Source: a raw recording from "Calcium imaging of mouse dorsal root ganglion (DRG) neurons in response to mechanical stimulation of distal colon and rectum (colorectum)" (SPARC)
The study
Mouse colorectum, spinal nerves and T12 to S1 DRGs are kept together ex vivo in 32–34°C Krebs solution. The colorectum is distended, sheared by fluid flow, then perfused with chemicals, to characterise colorectal sensory neurons and map where they lie.

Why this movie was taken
It is one of many recordings collected across ganglia, mice and stimuli, not chosen for what it shows; it may be uneventful. It films a T12 DRG of mouse 20200312 (female, 21.7 weeks, zymosan group; treatment not explained). The file name indicates mucosal shear; "Lyr1" is unexplained. VGLUT2 sensory neurons express GCaMP6f (brighter when calcium rises); only a small share of a ganglion's neurons serve the colon. Top: widefield fluorescence, reduced in size. Bottom: same field, aligned, each spot's rise over baseline relative to its surroundings (black none, white 4%), lightly smoothed in space and time. It hides field-wide changes; focus shifts, movement or debris can light it up, and rings or crescents during shifts are probably dust. 175 frames, 0 to 34.8 s, one in 12 kept, so brief events can be missed. Stimulus onset and scale are not recorded.

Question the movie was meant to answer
Do any neurons in this ganglion change calcium during mucosal shear, and if so which and when?

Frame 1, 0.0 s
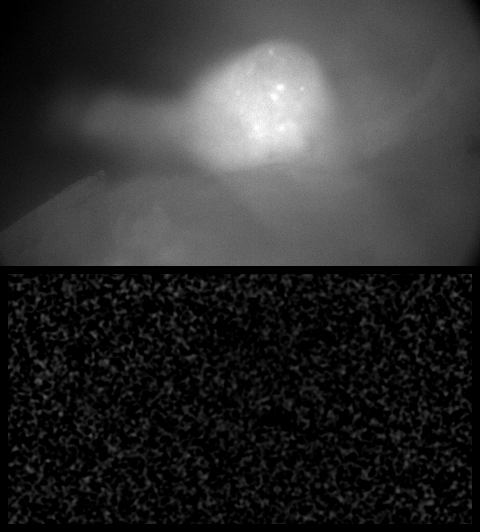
The T12 ganglion houses the cell bodies of sensory neurons, packed in a dense swelling that tapers on one side into a dimmer bundle of axons, a root or spinal nerve. Each neuron sends one branch to the periphery and another toward the spinal cord. The few that serve the colorectum end in its wall, where shear across the mucosa could open mechanically gated channels in their endings, or act indirectly through epithelial cells that release transmitter. Spikes would then travel to the ganglion and, on invading the soma, open voltage-gated calcium channels; GCaMP6f reports that calcium entry. The experiment asks whether any soma here is recruited this way.

At this moment the ganglion appears to be at rest. The diffuse glow probably sums baseline GCaMP6f from many VGLUT2 neurons at different depths, and a handful of brighter spots stand out within it. These may be somata with high resting calcium or strong expression, or damaged or autofluorescent cells; brightness alone does not mean firing. The rise-over-baseline map shows only fine speckle, with no cell-sized focus in the ganglion, so no neuron is detectably raising its calcium yet. Whether shear has begun is unknown.

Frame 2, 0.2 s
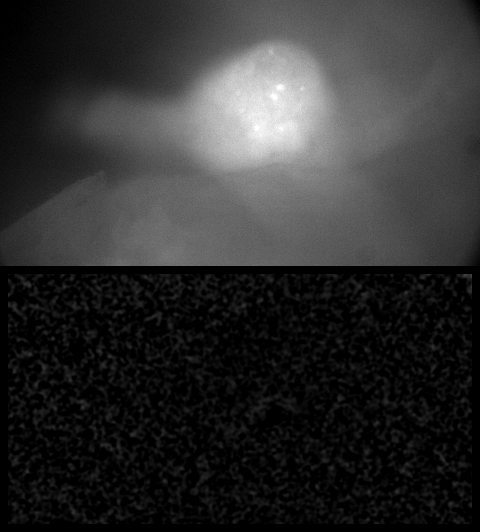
The ganglion's neurons stay at rest over this fifth of a second. The same few bright somata or autofluorescent bodies keep their places. They look slightly crisper, but the rise-over-baseline map shows no matching cell-sized focus, so this is more likely a small focus or noise difference than calcium entry. The speckle across ganglion, nerve and surrounding tissue has, if anything, become fainter, and it respects no anatomical boundary, as noise would.

In other neurons GCaMP6f begins to brighten within tens to hundreds of milliseconds of a spike burst, so a strongly firing soma near the focal plane could already have started to show. None does. That rules out little: single spikes may load too little calcium into a large sensory soma to be seen through this haze, deeper cells are blurred, and shear may not have started.

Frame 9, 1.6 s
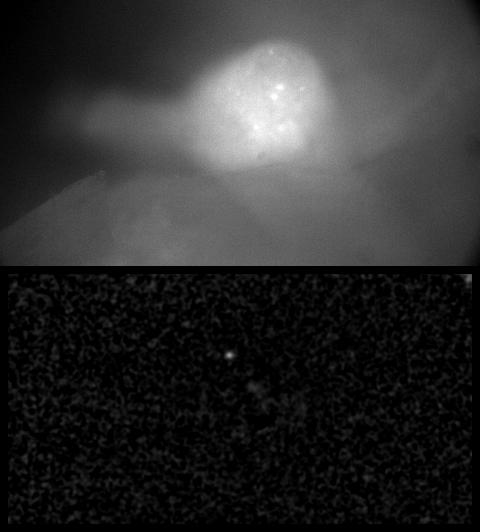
Two neurons in the T12 ganglion have probably begun to load calcium. The first is a soft, blurred source beside the deeper bright bodies; it rises above the speckle from about 0.8 s and brightens in place through 1.6 s. A soma at this same spot is strongly active in other recordings of this ganglion, and looks sharp at a second focal plane, so an out-of-focus cell is a better reading than tissue movement. The second, in the half nearer the axon bundle, is compact and sharp: barely detectable at 1.2 s, it stands about 3% above its surroundings by 1.6 s, while most resting bright bodies show no matching rise.

In DRG somata imaged this way, GCaMP6f can separate single spikes at up to 4 Hz (PMC6513768), so a rise completed in roughly 0.4 s needs only one or a few spikes. Colonic shear could be driving these cells, but with onset unrecorded, spontaneous firing remains possible.

A still fainter glow borders a dark speck drifting along the ganglion's lower margin and is too ambiguous to count.

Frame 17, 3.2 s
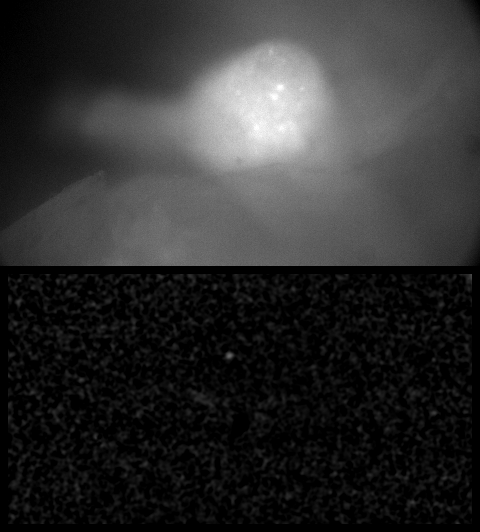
The sharp neuron nearer the axon bundle holds its calcium about 2.5–3% above its surroundings until 3.0 s and has begun to fall at 3.2 s, in the same place throughout. GCaMP6f in these somata follows single spikes at low rates, so a plateau of about a second and a half implies repeated spikes whose calcium entry roughly balances removal by plasma-membrane pumps, ER uptake and mitochondria. Sustained drive from a colonic ending would do this, but so would ongoing spontaneous firing.

The blurred neuron beside the deeper bright bodies behaves differently: it peaks near 1.8 s and is back in the speckle by about 2.4 s, as expected of a shorter burst in a cell outside the focal plane.

A separate diffuse patch appears nearer the axon bundle from about 2.4 s. Nothing bridges the gap between the two, so they look like different sources rather than one drifting object. Meanwhile a dark speck does travel along the ganglion's lower margin and is probably debris. The new patch could be a deep soma, but it is too faint and formless to call.

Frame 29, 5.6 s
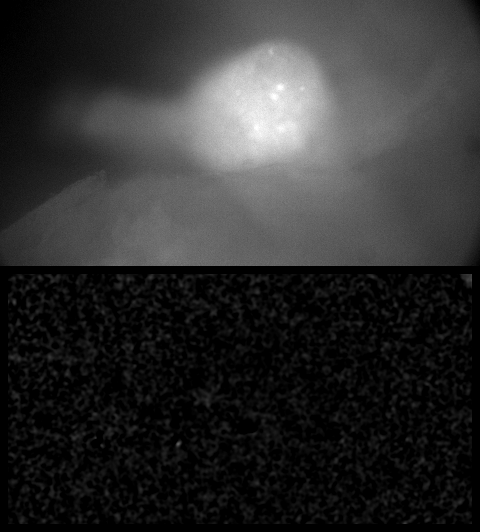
The sharp neuron is clearing its calcium. Its signal falls from 3.0 s, is roughly a quarter of the plateau at 3.6 s and reaches the noise by about 3.8 s, without returning by 5.6 s. Loss over some 0.8 s, in place and without change of size, is what GCaMP6f should show when a soma stops firing: in these neurons the signal falls far enough within a quarter of a second to separate spikes at 4 Hz (PMC6513768). The short train therefore remains the simplest reading, and the cell a good candidate for one that fired, though nothing shows what drove it.

The dark speck has not left. It wanders to and fro along the ganglion's lower margin, and a thin bright rim flickers beside it, so it is probably a loose particle in front of the tissue, not a cell. The point that appears around 5.0–5.6 s lies outside the ganglion, where somata are not expected.

The diffuse patch toward the axon bundle lingers just above the speckle. It does not follow the particle, so it may be a deep, blurred soma, but it has no clear onset and decay to identify it.

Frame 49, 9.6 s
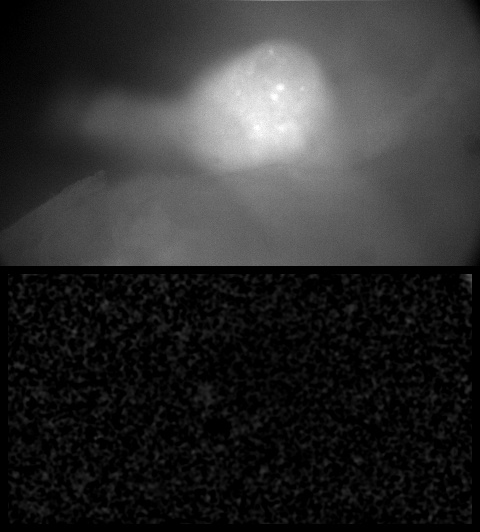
The ganglion's neurons remain quiet from 5.6 to 9.6 s, with no soma showing a convincing new calcium rise. The sharp neuron that fired early does not light again, nor does the blurred cell beside the deeper bright bodies, so neither shows a sustained or repeating response over this interval. The bright bodies also stay at their resting level, as expected of strongly expressing or autofluorescent cells that are not being driven.

The faint patch where the ganglion narrows toward the axon bundle flickers around the level of the speckle throughout. The dark area close to it by 9.6 s is the wandering particle, which has travelled along the lower margin toward the axon bundle while the patch stayed where it was. The two are therefore probably unrelated, and the ganglion itself scarcely moves. An out-of-focus soma firing weakly could explain the patch, but without a clear transient it cannot be counted. The point outside the ganglion is gone by 7.0 s, consistent with debris or a tissue edge.

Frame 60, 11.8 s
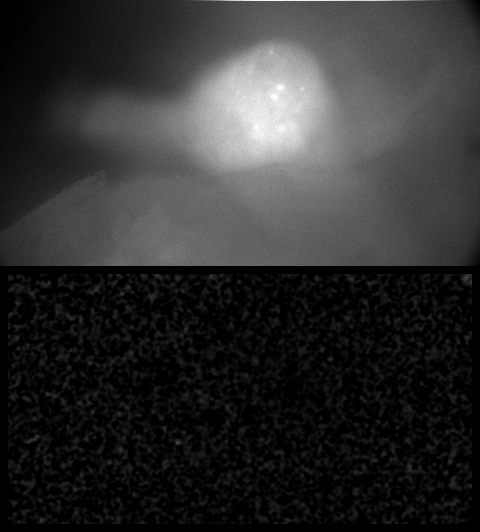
The T12 neurons stay quiet for another two seconds: no soma shows a clear calcium rise, and the sharp neuron that fired in the first seconds does not light again. About eight seconds of silence makes sustained or regularly repeating firing in that cell unlikely, unless its later spikes load too little calcium to rise above the haze. It fits a single short train.

The faint patch near the axon bundle persists through 11.4 s, then sinks almost into the speckle by 11.8 s. The dark area beside it is the particle that has been wandering along the lower margin; it arrived only recently, long after the patch appeared, so it neither explains the patch nor rules out a cell. A deep soma firing weakly for several seconds and then stopping would look like this, but so would an imaging artefact at this faintness.

A tiny point at 11.8 s lies on the tissue margin outside the ganglion, so it is not a sensory soma here. Whether shear is under way is still unknown.

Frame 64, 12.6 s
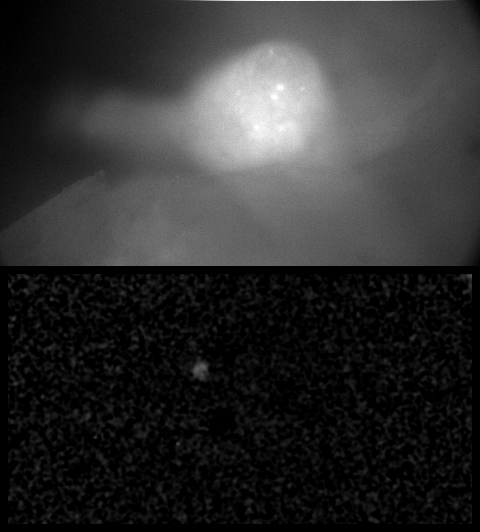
A neuron on the ganglion's shoulder, where it narrows into the axon bundle, has probably begun to load calcium. A focus emerges from the speckle at 12.0 s and strengthens through 12.6 s in place. Growth over about half a second fits a short spike train invading one soma and opening its calcium channels faster than pumps and buffers can offset the influx. Its outline is nearly twice as broad as that of the sharp neuron that fired early, as expected of a soma out of focus.

The blurred cell beside the deeper bright bodies also lights again from 12.0 to 12.6 s, at the site of its rise in the first two seconds. A soma there is active in other recordings of this ganglion, so this is probably a second weak burst from the same neuron, nearly coincident with the shoulder cell's onset. A shared drive is possible, but two cells overlapping once could be chance.

The ganglion does not shift or sharpen detectably at this moment, and the dark area near its lower edge is the wandering particle, well away from both. The point outside the ganglion is not a soma. Any link to shear remains unknown.

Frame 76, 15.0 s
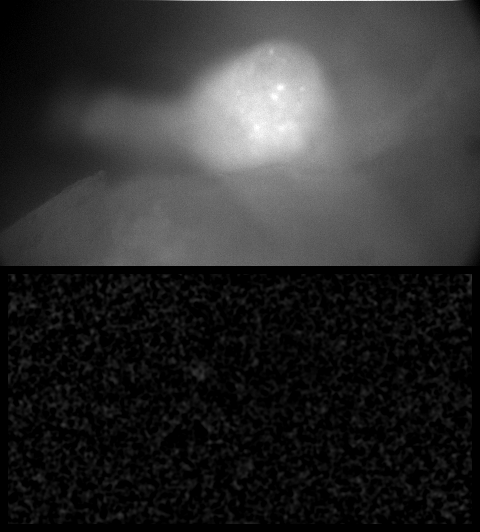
The neuron on the ganglion's shoulder has probably fired a short burst and is now clearing its calcium. Its focus peaks around 13.0–13.6 s at roughly 2.5% above its surroundings, then dims in place and is barely above the speckle by 15.0 s. A rise of about a second followed by a decay over one to two seconds fits a spike train that slows and stops while pumps, ER and mitochondria remove calcium from the soma; the decay is slower than the sharp neuron's early in the movie, so its firing may have tapered. The dark area near the lower edge that moves and shrinks in these seconds is the wandering particle, not the ganglion, which stays still.

A fainter point beside the upper bright bodies holds its place from about 13.0 to 14.2 s before fading. A soma at this site is strongly active in a distension recording of the same ganglion, so this is probably a second, weaker burst in a real neuron.

Colonic mucosal afferents are usually silent at rest and answer light stroking with a brief burst (PMC6288476), so shear is a possible drive, but spontaneous bursts would look the same.

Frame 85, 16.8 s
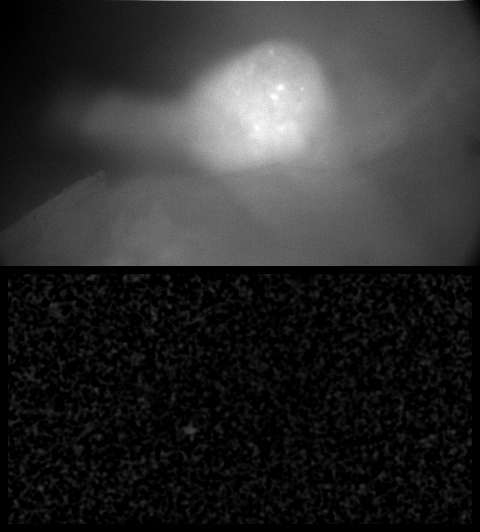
The shoulder neuron has finished clearing its calcium: its focus is a faint remnant at 15.2 s and is lost in the speckle by about 15.6 s, with no convincing second rise through 16.8 s. That completes a gradual decay of about two seconds from its peak, which supports a short burst rather than sustained drive, though it still cannot be tied to shear.

The bright focus that appears at the ganglion's lower margin, toward the axon bundle, is probably not a neuron. It is present at 16.0 s and strongest around 16.4–16.6 s. The wandering particle, still a dark spot close by at 15.8 s, vanishes just as this focus appears next to it. A particle that blocks the ganglion's glow looks dark in front of it, but may look bright once it slips past the margin over dimmer background. That single object explains both the loss and the gain, so I would not count the focus as a responder. The resting bright bodies remain unrecruited.

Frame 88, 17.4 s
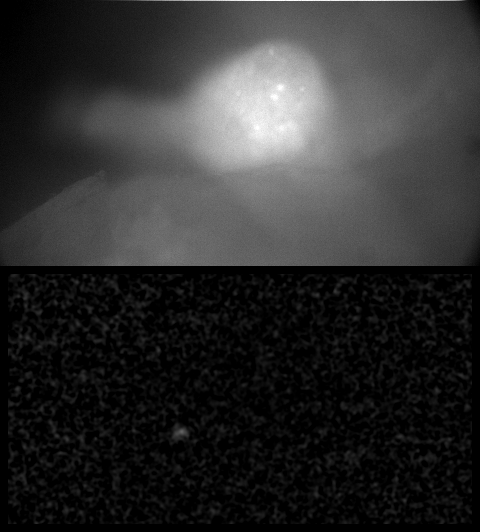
No T12 soma gains calcium over these 0.6 s, and the focus at the ganglion's lower margin now looks still less like a neuron. It brightens from 16.8 to 17.4 s, as a cell loading calcium might. However, its centre also slides toward the axon-bundle side by about most of its own width, mainly by 17.2 s, while the resting bright bodies keep their places. A soma held among its satellite glia and connective tissue should not travel independently of its ganglion, and the focus now lies just beyond the blurred margin. It continues the path of the particle that had wandered along that margin, so debris carried by the bath is the best explanation.

This strengthens the doubt I raised at 16.8 s: I would drop this focus as a candidate. Neither the sharp neuron of the first seconds nor the shoulder neuron fires again detectably, and their transients still have no known link to shear.

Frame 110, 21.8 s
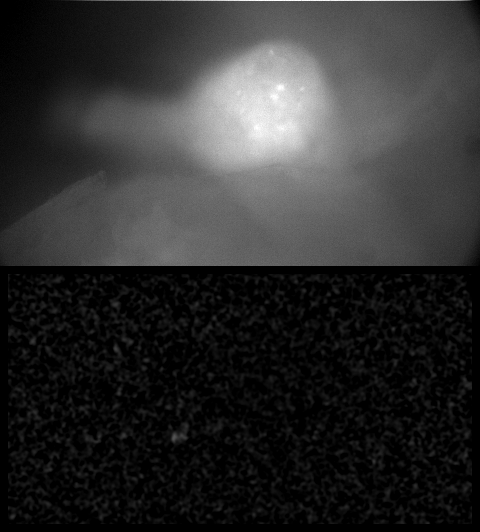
The T12 ganglion stays quiet for these 4.4 s: no soma within it gains calcium, and neither the sharp neuron of the first seconds nor the shoulder neuron lights again. The shoulder neuron has now gone about six seconds without a second detectable transient, so its activity still looks like one short burst rather than a repeating response.

The focus beyond the lower margin lingers, fluctuating at a similar strength until about 21 s before it weakens, elongates and breaks up by 21.8 s. It creeps farther from the ganglion, much more slowly than before, as a particle would that has drifted off the ganglion and caught on the tissue beside it. A soma with ongoing spikes could hold a signal this long, but it would not have arrived by sliding, and DRG somata are not expected outside the ganglion's outline. A small glint at the exposed tip of the underlying tissue around 20.4 s also suggests slight movement there. I still would not count it as a responder.

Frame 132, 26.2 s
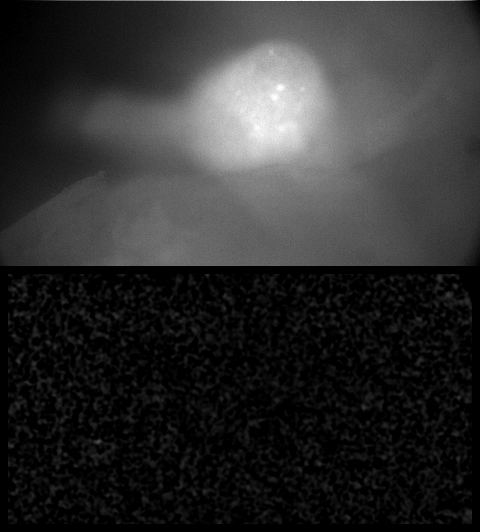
A blurred neuron on the far side of the deeper bright bodies, away from the axon bundle, has probably begun to load calcium. A soft focus rises there from about 22.8 s, is clearest near 23.6 s, dips, and is weakly raised again at 24.4–25.2 s, always in one place and less than 1% above its surroundings. In other recordings of this ganglion, made at a second focal plane, a sharp soma at this spot is strongly active, so an out-of-focus cell firing a few spikes is more likely than movement. The shoulder neuron, now about 11 s past its burst, stays silent.

The focus beyond the ganglion's lower margin lingers, still compact at 24.0 s but creeping farther from the ganglion, and sinks into the speckle by 24.8–25.4 s. Its travel and place favour a particle that moves off or out of focus, not slow calcium clearance.

The exposed tip of the underlying tissue glints faintly on and off, still present at 26.2 s. A sharp edge there would light up with slight movement, so it probably does not report neuronal calcium.

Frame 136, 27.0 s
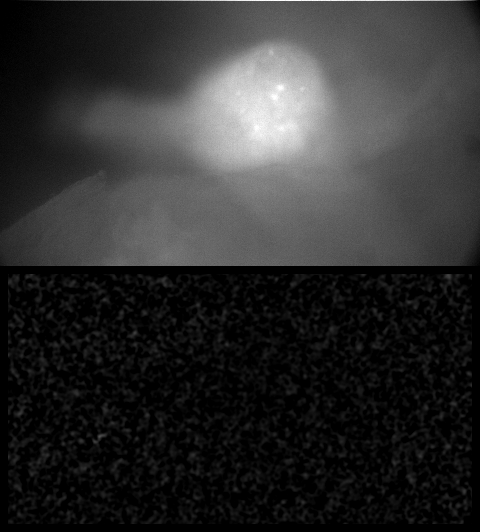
The T12 ganglion's neurons stay at rest for another 0.8 s. No soma gains calcium above the speckle, and neither the early candidate nor the shoulder neuron, now about 12 s past its burst, fires again detectably. This silence adds little against a response to shear, since a few spikes in a deep soma could still be lost in the haze.

The only persistent signal remains outside the ganglion, at the exposed tip of the underlying tissue. It changes from a compact point at 26.2–26.6 s into a thin, bent streak at 26.8–27.0 s. A soma loading or clearing calcium would brighten or dim while keeping its cell-sized outline, so this change of shape supports the earlier reading of a tissue edge shifting slightly. Bath flow or movement transmitted from the attached colorectum could nudge it, but the source is a guess, and it does not show when shear began.

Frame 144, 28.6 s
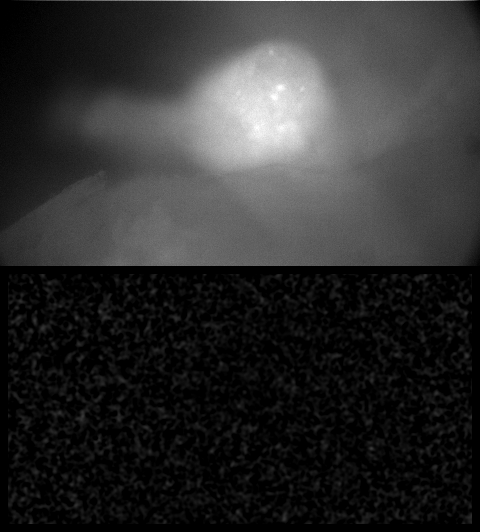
The T12 ganglion's neurons show no convincing calcium rise from 27.0 to 28.6 s. The resting bright bodies hold their places without gaining signal, and the shoulder neuron, about 15 s past its peak, remains silent. The blurred neuron on the far side of the deeper bright bodies, weakly active a few seconds earlier, barely reaches the level of the speckle after 28.2 s. If shear is still acting, it is not strongly recruiting a visible soma; if it has ended or not begun, this quiet is simply rest.

The exposed tip of the underlying tissue has stopped signalling too. Its bent streak persists at 27.2 s, shrinks to a faint fleck by 27.6–28.0 s and is lost in the speckle by 28.4 s. Having come and gone with changes of shape, it fits an edge that shifted slightly and, for now, settled back.

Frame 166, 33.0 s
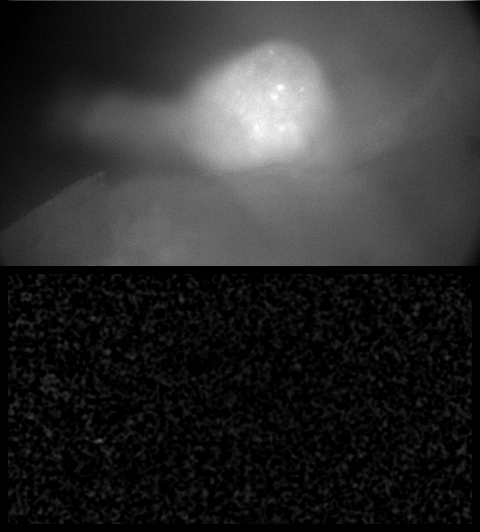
The blurred neuron on the far side of the deeper bright bodies is probably firing again, weakly and intermittently. Its soft focus is raised at about 29.0–29.6 s and for most of 30.2–32.6 s, at roughly half a percent above its surroundings, then dips into the speckle by 33.0 s. It lies where a soma is clearly active in other recordings of this ganglion, so a few spikes in an out-of-focus cell are more likely than a focus change. A second patch beside it flashes at 31.2–31.6 s; that site is also active in a distension recording, but here it is brief, and the bright bodies sharpen very slightly at the same moment, so it stays doubtful.

Neither the sharp neuron of the first seconds nor the shoulder neuron, now nearly 20 s past its peak, shows another rise. Each fits a cell that fired one isolated burst.

The exposed tip of the underlying tissue glints again around 30 s, fades, and returns as a short streak at 33.0 s. Its repeated flicker still suggests slight movement of a tissue edge, probably from bath flow or handling, rather than neuronal firing.

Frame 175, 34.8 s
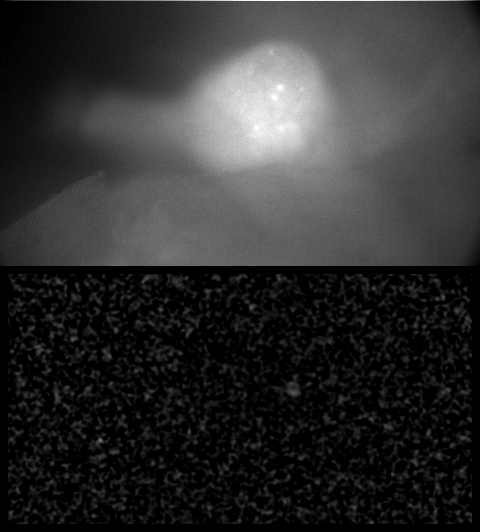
The blurred neuron on the far side of the deeper bright bodies is active again and gaining calcium as the recording ends. Its soft, roughly cell-sized focus returns by about 33.4 s at the place where it rose weakly before, holds through 34.2 s and is clearest at 34.6–34.8 s, at nearly 1% above its surroundings, while the neighbouring bright bodies show no comparable rise. Repeated rises at one spot, where a soma is also active in other recordings of this ganglion, fit intermittent spikes in an out-of-focus cell. The speckle strengthens everywhere at 34.8 s, probably because less smoothing is possible at the end, so part of the last increase is noise, and no decay follows to time.

Neither the sharp neuron of the first seconds nor the shoulder neuron fires again. The movie therefore offers two clear transients, in the sharp neuron at 1.2–3.8 s and the shoulder neuron at 12.0–15.4 s, and weak, blurred activity at a few other sites. With shear onset unrecorded, none can be called a shear response.

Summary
The T12 ganglion holds the cell bodies of sensory neurons. Those serving the colorectum should turn mucosal shear into spikes at endings in its wall; spikes invading the soma admit calcium, which GCaMP6f reports. Most visible neurons stayed near rest for all 34.8 s, and the few bright bodies kept their places without sustained rises. A sharp soma nearer the axon bundle rose from 1.2 to 1.6 s, held about 3% to 3.0 s and cleared by 3.8 s, as a short spike train would. A blurred soma on the shoulder rose from 12.0 s, peaked at 13.0–13.6 s and faded by 15.6 s. Three weaker, blurred sources were probably cells too, because somata at the same spots are active in other recordings of this ganglion: one beside the deeper bright bodies (0.8–2.2 and 12.0–12.6 s), one beside the upper bright bodies (about 13.0–14.2 s), and one on the far side of the deeper ones, intermittently from 22.8 s to the end. A particle wandered along the lower margin, dark in front of the ganglion and apparently bright once beyond it from 16.0 s, so the long signal there is not neuronal. Flicker at the tissue tip probably reflects movement.

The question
The movie answers this only partly. Two neurons probably changed calcium clearly, at 1.2–3.8 s and 12.0–15.4 s, and three others weakly, at about 1% or less. Because shear onset is unrecorded, none can be called a shear response, nor can its latency be given. In a shear recording of an L6 ganglion from another mouse, many somata rise together within about a second as the ganglion jolts; here activity is scattered and no jolt is seen. Sparse recruitment would suit T12, where only a few scattered neurons were traced from the mouse distal colon (PMC11263295). Deep somata, single spikes and field-wide changes could have been missed, so the quiet cells are not proven unresponsive.

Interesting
1. The sharp and shoulder neurons each gave one transient and then none for the rest of the movie. Colonic mucosal afferents are usually silent at rest and answer stroking with a brief burst (PMC6288476), so they could be such afferents, or spontaneously firing cells; confidence that they fired is moderate to good, and the cause is unknown. Repeated, time-stamped shear interleaved with no-flow periods would separate these, and cutting or blocking the colonic nerve supply should abolish a gut-driven response.

2. The two sites beside the deeper bright bodies are active in shear and distension recordings alike, one of them already at the start of a distension recording. Afferents sensitive to both stretch and mucosal distortion were not found in the mouse splanchnic supply (PMC6288476), whose somata lie in T10–L1, so ongoing spontaneous firing is a plausible, unproven explanation. A recording with no stimulus, and block of the nerve, would test it.

3. The bright bodies stayed bright without a clear transient. They may express much GCaMP6f, hold high resting calcium after injury, or be autofluorescent. I am sure they are steady, not why. Imaging at a calcium-insensitive excitation wavelength, a viability dye and a brief high-potassium challenge would distinguish these.

